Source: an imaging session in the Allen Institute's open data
# Deep neurons of mouse visual cortex change more with a glance than with repetition

A mouse with its head fixed watches the same photograph flash again and again. One might expect its visual neurons to give the same answer each time, only fading as the picture grows stale. The 148 deep neurons recorded here behaved differently. Those that preferred the picture answered the tenth flash almost as strongly as the first, although the signal from the surrounding tissue fell by a third. What changed their answer was the mouse itself. A few times a minute its eye jumped to a new resting place, and the average picture-driven cell responded twice as strongly at its best eye position as at its worst. When the mouse ran, responses grew by two thirds and a slow rhythm in the tissue subsided.

These are observations from one session in one animal. Results from other work are named as such, and the mechanisms are proposals.

## The circuit and the experiment

The primary visual cortex receives the retinal image by way of the thalamus. Each of its neurons responds to particular patterns within a limited patch of the visual field, its receptive field. The cells here were excitatory neurons 375 µm below the surface, in an area of about 350 by 400 µm. That depth is nominally upper layer 5, near the border with layer 4. Layer 5 is a main output of the cortex, with axons to other cortical areas, the striatum and the midbrain.

The neurons made GCaMP6f, a protein that brightens as calcium enters an active cell. Responses below are percentage increases in that brightness. The microscope also collected light from the neuropil, the mesh of axons and dendrites between the cell bodies. The neuropil signal pools the processes of many excitatory cells, near and distant, along with out-of-focus light from other depths. Its estimated contribution has been removed from the cells' responses, and it serves as a separate measure of the wider network.

The mouse, a 109-day-old male, had learned to lick for water when a flashing picture changed. It had trained on a different set of pictures and had seen the present eight in three earlier sessions. On this day the spout was withdrawn and it only watched. For an hour, pictures appeared for a quarter of a second, separated by half a second of grey. The picture changed 354 times, typically after 12 flashes, and 194 flashes were left out. Five minutes of grey screen came before and after. Ten showings of a 30-second film ended the session.

## Each picture recruits a small team

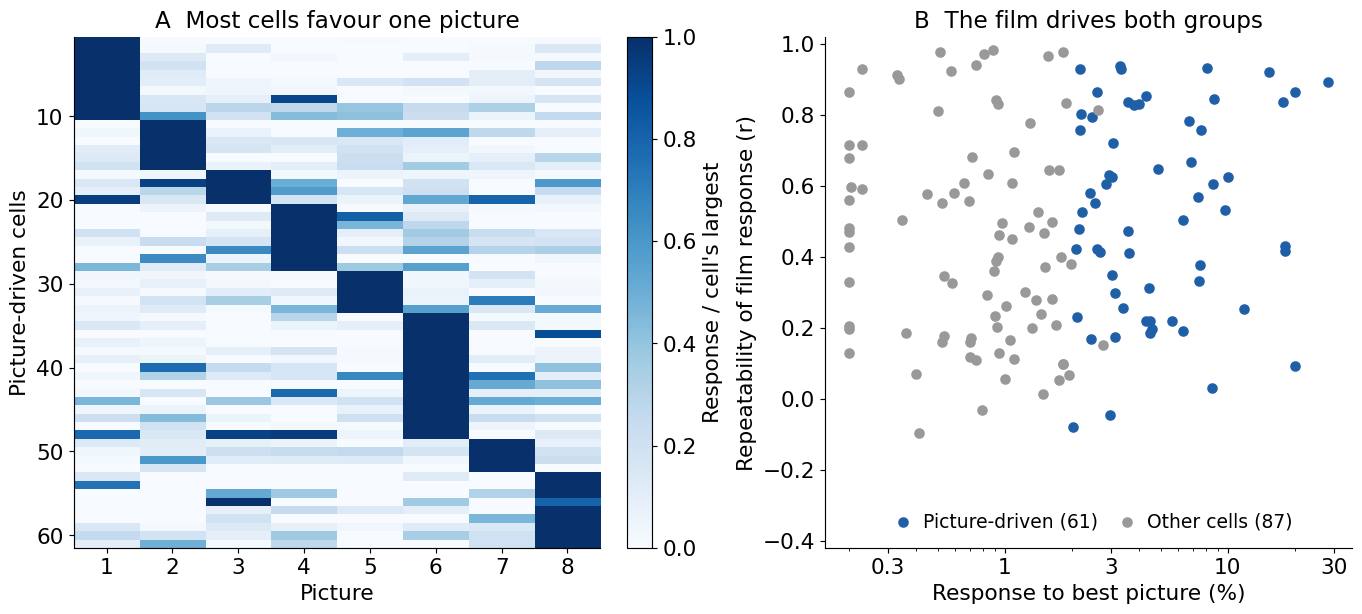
Sixty-one of the 148 cells (41%) responded reliably to at least one picture with a rise of 2% or more. I call these the picture-driven cells. The boundary is a convention: 91 cells reached 1%, and 23 reached 5%. With most of the neuropil's light left in, nearly every cell would appear to respond. The typical driven cell rose by 4% and was halfway to its peak 115 ms after the picture appeared.

The cells were selective (panel A). Forty-four of the 61 passed the 2% mark for just one picture, although most gave weaker responses to others. The second-best picture typically evoked 31% of the best response. Sixty had the same favourite in two separate halves of the data. Each picture drove a team of 7 to 18 cells past the mark. The population identified the picture on 88% of single flashes, where guessing would give 12.5%. Similar selectivity is known from the upper layers in this task (Garrett and colleagues, 2020).

Many of the remaining cells were simply waiting for another stimulus. The film evoked repeatable responses in 98 cells, including 48 of the 87 that the pictures had failed to drive. The size of a cell's picture response said almost nothing about how faithfully it followed the film (panel B; rank correlation 0.07). Only 39 cells met neither criterion. Eight still pictures probably contain too few of the patterns, and none of the motion, that these neurons require.

## A shift of the eye reshuffles the team

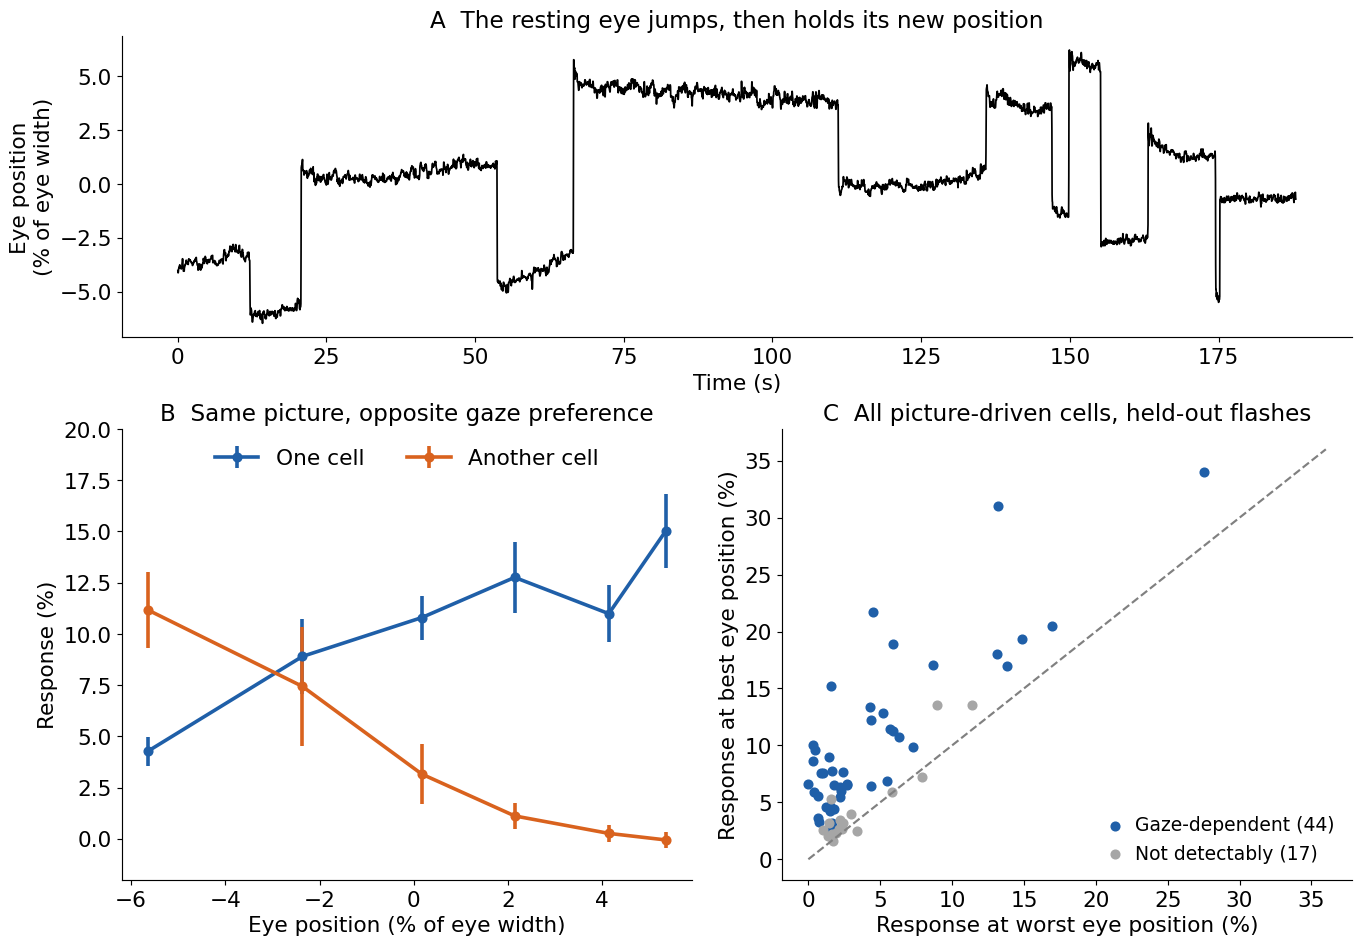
The mouse was still for 85% of the flashes, but its eye was not. In those 51 minutes it made 182 saccades, or rapid jumps, and often held the new position for tens of seconds (panel A). Divide the horizontal positions into three equally common groups, and the two outer groups lie 8% of the eye's width apart. That is very roughly 10 degrees of visual angle; the camera was not calibrated for gaze.

This small shift mattered to 44 of the 61 driven cells. Nineteen responded best with the eye to one side, 14 with it to the other, and 11 with it in the middle. Panel B shows a clear pair, 110 µm apart and tuned to the same picture. Between the outer eye positions one cell's response grew from 5% to 13%, while the other's collapsed from 10% to 0.3%.

Across all driven cells, the response averaged 8.8% at each cell's best eye position and 4.3% at its worst (panel C). This twofold difference was measured on flashes that played no part in choosing the positions. It vanished when the eye record was shifted in time. Gains and losses nearly cancelled, so the summed response differed by only 9% between the two sides. An average over cells would have hidden most of the effect.

Gaze even altered which picture a cell liked best. Two samples of flashes taken at the same eye position agreed on a cell's favourite 85% of the time, and samples from opposite sides agreed only 62% of the time. A readout of picture identity learned at one side scored 83% there and 69% at the other. The code was therefore only partly tolerant of eye movement. Gaze was also far from the only source of variability. It explained 6% of the flash-to-flash variance in the median cell and 38% in the most sensitive.

Eye position was correlated with pupil size and with small displacements of the brain, both between 0.5 and 0.6 in magnitude. This is plausible, since saccades in head-fixed mice accompany attempted head turns (Zahler and colleagues, 2021). Yet more than 30 cells remained gaze-dependent after allowing for pupil, displacement and elapsed time. The cells' resting brightness differed by a median of only 0.2% across eye positions, which argues against their slipping out of focus. Responses also stepped within seconds of a saccade while the picture stayed the same. Where a cell's gaze preference predicted a large step, the direction was right in 78% of 313 cases.

The likeliest mechanism is the simplest one. The eye moves the picture across the retina, so an edge slides into one cell's receptive field and out of another's. In support, among the few cells that were gaze-dependent for more than one picture, four favoured opposite sides for different pictures, while three kept the same side. A fixed signal about where the eye points would not produce such reversals. The receptive fields were not mapped, so this remains an inference.

## Repetition weakens the neuropil more than the driven cells

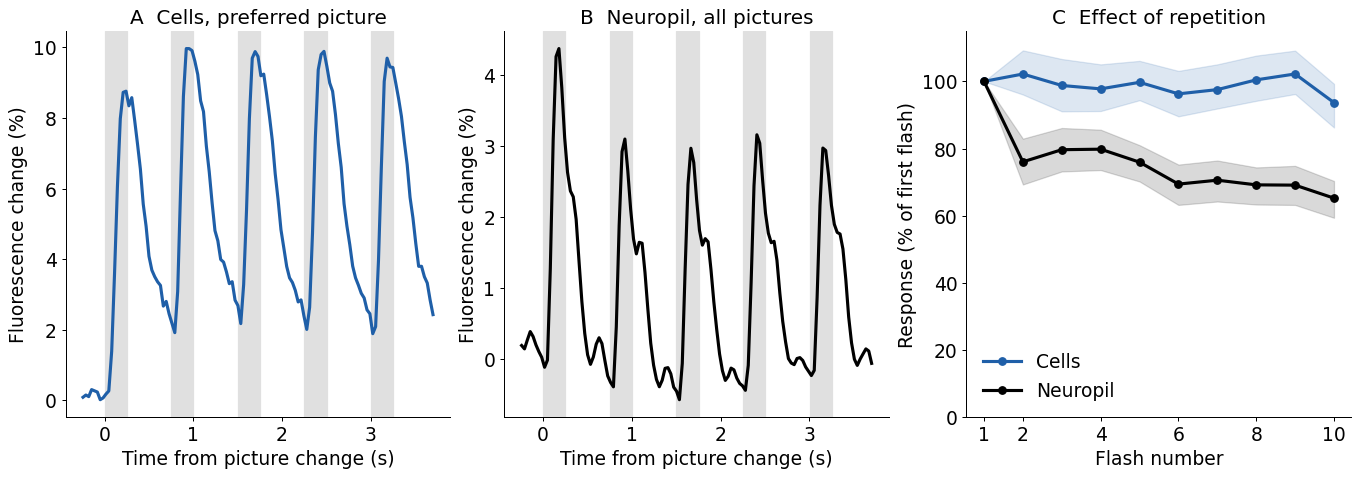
The neuropil adapted as expected (panels B and C). Its response to the second flash of a picture was 76% of the first, and by the tenth it was 65%. A new picture evoked 1.51 times the response of late repeats, meaning the sixth flash onward (95% interval 1.43 to 1.59). All eight pictures showed this advantage.

The driven cells kept responding (panels A and C). Their later flashes rode on the fading glow of the one before, and the omitted flashes revealed how much glow to allow for. With that allowance, the first flash of the preferred picture evoked only 1.06 times the late response (0.99 to 1.11). The flat average concealed real variety. Eleven cells weakened with repetition and ten strengthened, where chance would give about three in all. Each cell's tendency was moderately consistent across halves of the data (rank correlation 0.39). Even taking each cell in its own favoured direction, first and late flashes differed by a factor of only 1.2, against 2 for gaze.

The exact amount of adaptation is uncertain. The ratio was 1.19 for all cells and all pictures together, and 1.30 for the driven cells with no allowance for either glow or neuropil. Each of these is below the neuropil's value. The discrete calcium events supplied with the dataset disagreed, giving 1.8. Those events favour large, abrupt rises and probably retain some neuropil signal, but they leave open that first flashes evoke more bursts. The supported conclusion is that the driven cells' average calcium response adapted much less than their surroundings did.

Upper-layer neurons of the same mouse line adapt strongly during the active task, and a model with depressing synapses can use such adaptation to detect the changes (Hu and colleagues, 2021). My guess is that the neuropil here contains many adapting inputs of that kind. Inhibition might weaken along with them, leaving the best-tuned deep cells with a nearly constant net drive. Alternatively, adaptation may mainly remove weak responses that show up in pooled tissue. The contrast with the upper layers could reflect depth, passive viewing or the way responses are measured. With the glow and most of the neuropil's light left in, the whole population here also gives a ratio near 1.5.

The driven cells gave no sign of expecting the next flash, and none responded when it was omitted. Five other cells did brighten during the gap, by 1% to 6%, and one of them was already rising when the flash was due. These five tended to be more active on the long grey screen too, so they were probably being released from suppression by the pictures. The flash after a gap evoked 11% more than usual in the driven cells and 14% more in the neuropil, as a little extra recovery time would predict.

Nor did the cells tire over the hour. In the still mouse their responses were 16% larger in the last quarter than in the first, while the neuropil response fell by 11%. The growth need not mean learning. The pupil widened by 15% over the same period, and after allowing for pupil and gaze only a nonsignificant 2% remained. A readout learned in the first quarter still identified 84% of the pictures in the last.

## Running prolongs the response and quiets a slow rhythm

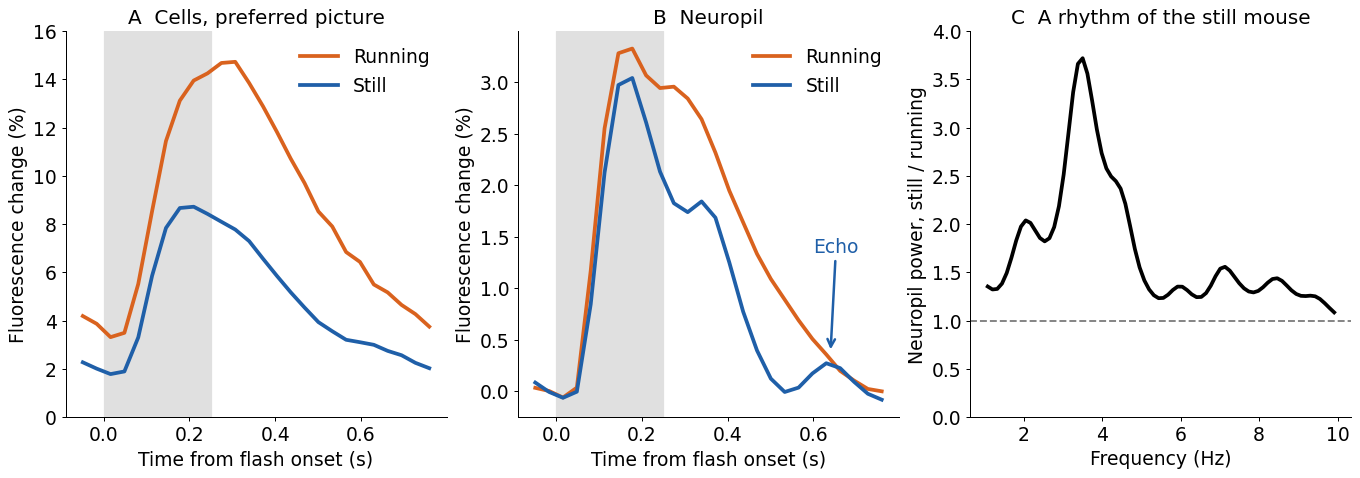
The mouse ran during 13% of the flashes, at about 28 cm/s, in clusters of bouts roughly four minutes apart. Running multiplied the response to the preferred picture by 1.67 (1.58 to 1.75; panel A). Twenty-nine of the driven cells increased significantly and three decreased. Picture identification from a single flash improved from 87% to 98%.

The gain built up during the response. It was 1.36 at around 0.1 s after onset and 1.89 at around 0.3 s. Gaze did not account for it, since the gain was 1.63 with the eye near centre. Arousal, as far as the pupil reveals it, explained only a part. In the still mouse, responses with a large pupil were 1.20 times those with a small one. At similar pupil sizes, running still gave a gain of 1.50.

The neuropil suggests why the late response gains most. It was about 1% brighter between flashes during running, but in both states it first rose by nearly the same amount from its starting level (panel B). During running it stayed high until the picture ended and then decayed smoothly. In the still mouse it dropped while the picture was still on the screen, and then it rang. Its three waves rose most steeply at 0.09, 0.32 and 0.58 s, a spacing of about four per second. The second wave could be a response to the picture's disappearance. The third, an echo about a tenth the size of the first, came while the screen was steadily grey. It followed all eight pictures and was absent during running.

The rhythm also appeared in fluctuations that were not locked to the flashes. Their power between 3 and 5 Hz was 2.8 times greater in stillness than in running, with the largest contrast at 3.5 Hz (panel C). Visual input promoted it. In the still mouse this power was 3.6 times its grey-screen level during flashes and 2.9 times during the film, so it did not need a periodic stimulus. Brain movement is an unlikely source, because movement at these frequencies was greater during running. The cell bodies showed the echo only faintly.

Familiar stimuli are known to evoke oscillations near 5 Hz in mouse visual cortex (Gao and colleagues, 2021), and the rhythm here may be a relative. A plausible mechanism is that, at rest, each volley of excitation recruits delayed inhibition in cortex or thalamus, followed by a rebound. Running would damp this cycle and let cells keep firing through the flash. That need not mean less inhibition overall, since running raises the activity of all three major inhibitory cell classes during vision (Pakan and colleagues, 2016). Neither inhibitory cells nor the thalamus were recorded here.

## Without a picture, the teams fall nearly silent

On the grey screen, with the mouse still, the average cell was clearly above its noise level 1.3% of the time. This compares with 2.1% during the flashes and 4.2% during the film. The minute or so of running on grey doubled that screen's figure, but five cells supplied three quarters of the rise and most cells showed none.

The picture-driven cells were the quieter ones at rest. They were active 0.7% of the time on grey and 2.9% during flashes. The other cells were active about equally in both, at 1.7% and 1.6%. Part of this contrast may be selection, because a cell that is never active is unlikely to be found at all.

Cells with the same favourite picture varied together from flash to flash more than other pairs did, with correlations of 0.040 against 0.008. Almost all of this arose while their own picture was showing, when the correlation reached 0.13. On the grey screen there was no difference: 0.011 against 0.010. Spontaneous activity thus showed no sign of rehearsing the teams. But more than half of the driven cells were clearly active for less than a second in all that time, too little to reveal who their partners might be.

Teammates were not neighbours either. Among pairs 25 to 250 µm apart, 9% to 14% shared a favourite, and so did 18% of more distant pairs, against 14% for all pairs. Only pairs closer than 25 µm stood out, at 29%, and such cells can share light. Spontaneous correlations were weak at all greater distances, averaging below 0.02 and falling with separation.

Neurons with similar responses are known to connect preferentially (Ding and colleagues, 2025). But two cells can prefer one photograph because of quite different features within it, as their opposite gaze preferences suggest. Teammates' responses to the film were indeed only faintly alike, with a correlation of 0.04 against about zero for other pairs. My guess is that these teams are largely temporary coalitions, assembled by a particular picture at a particular place on the retina.

In this mouse, then, the deep cells gave a sparse, sustained report of the retinal image. The picture and the gaze determined which cells responded. Running set how strongly and for how long. Whether the picture had just changed, the very thing the animal had been trained to notice, showed more plainly in the surrounding tissue than in the average response of these cells.

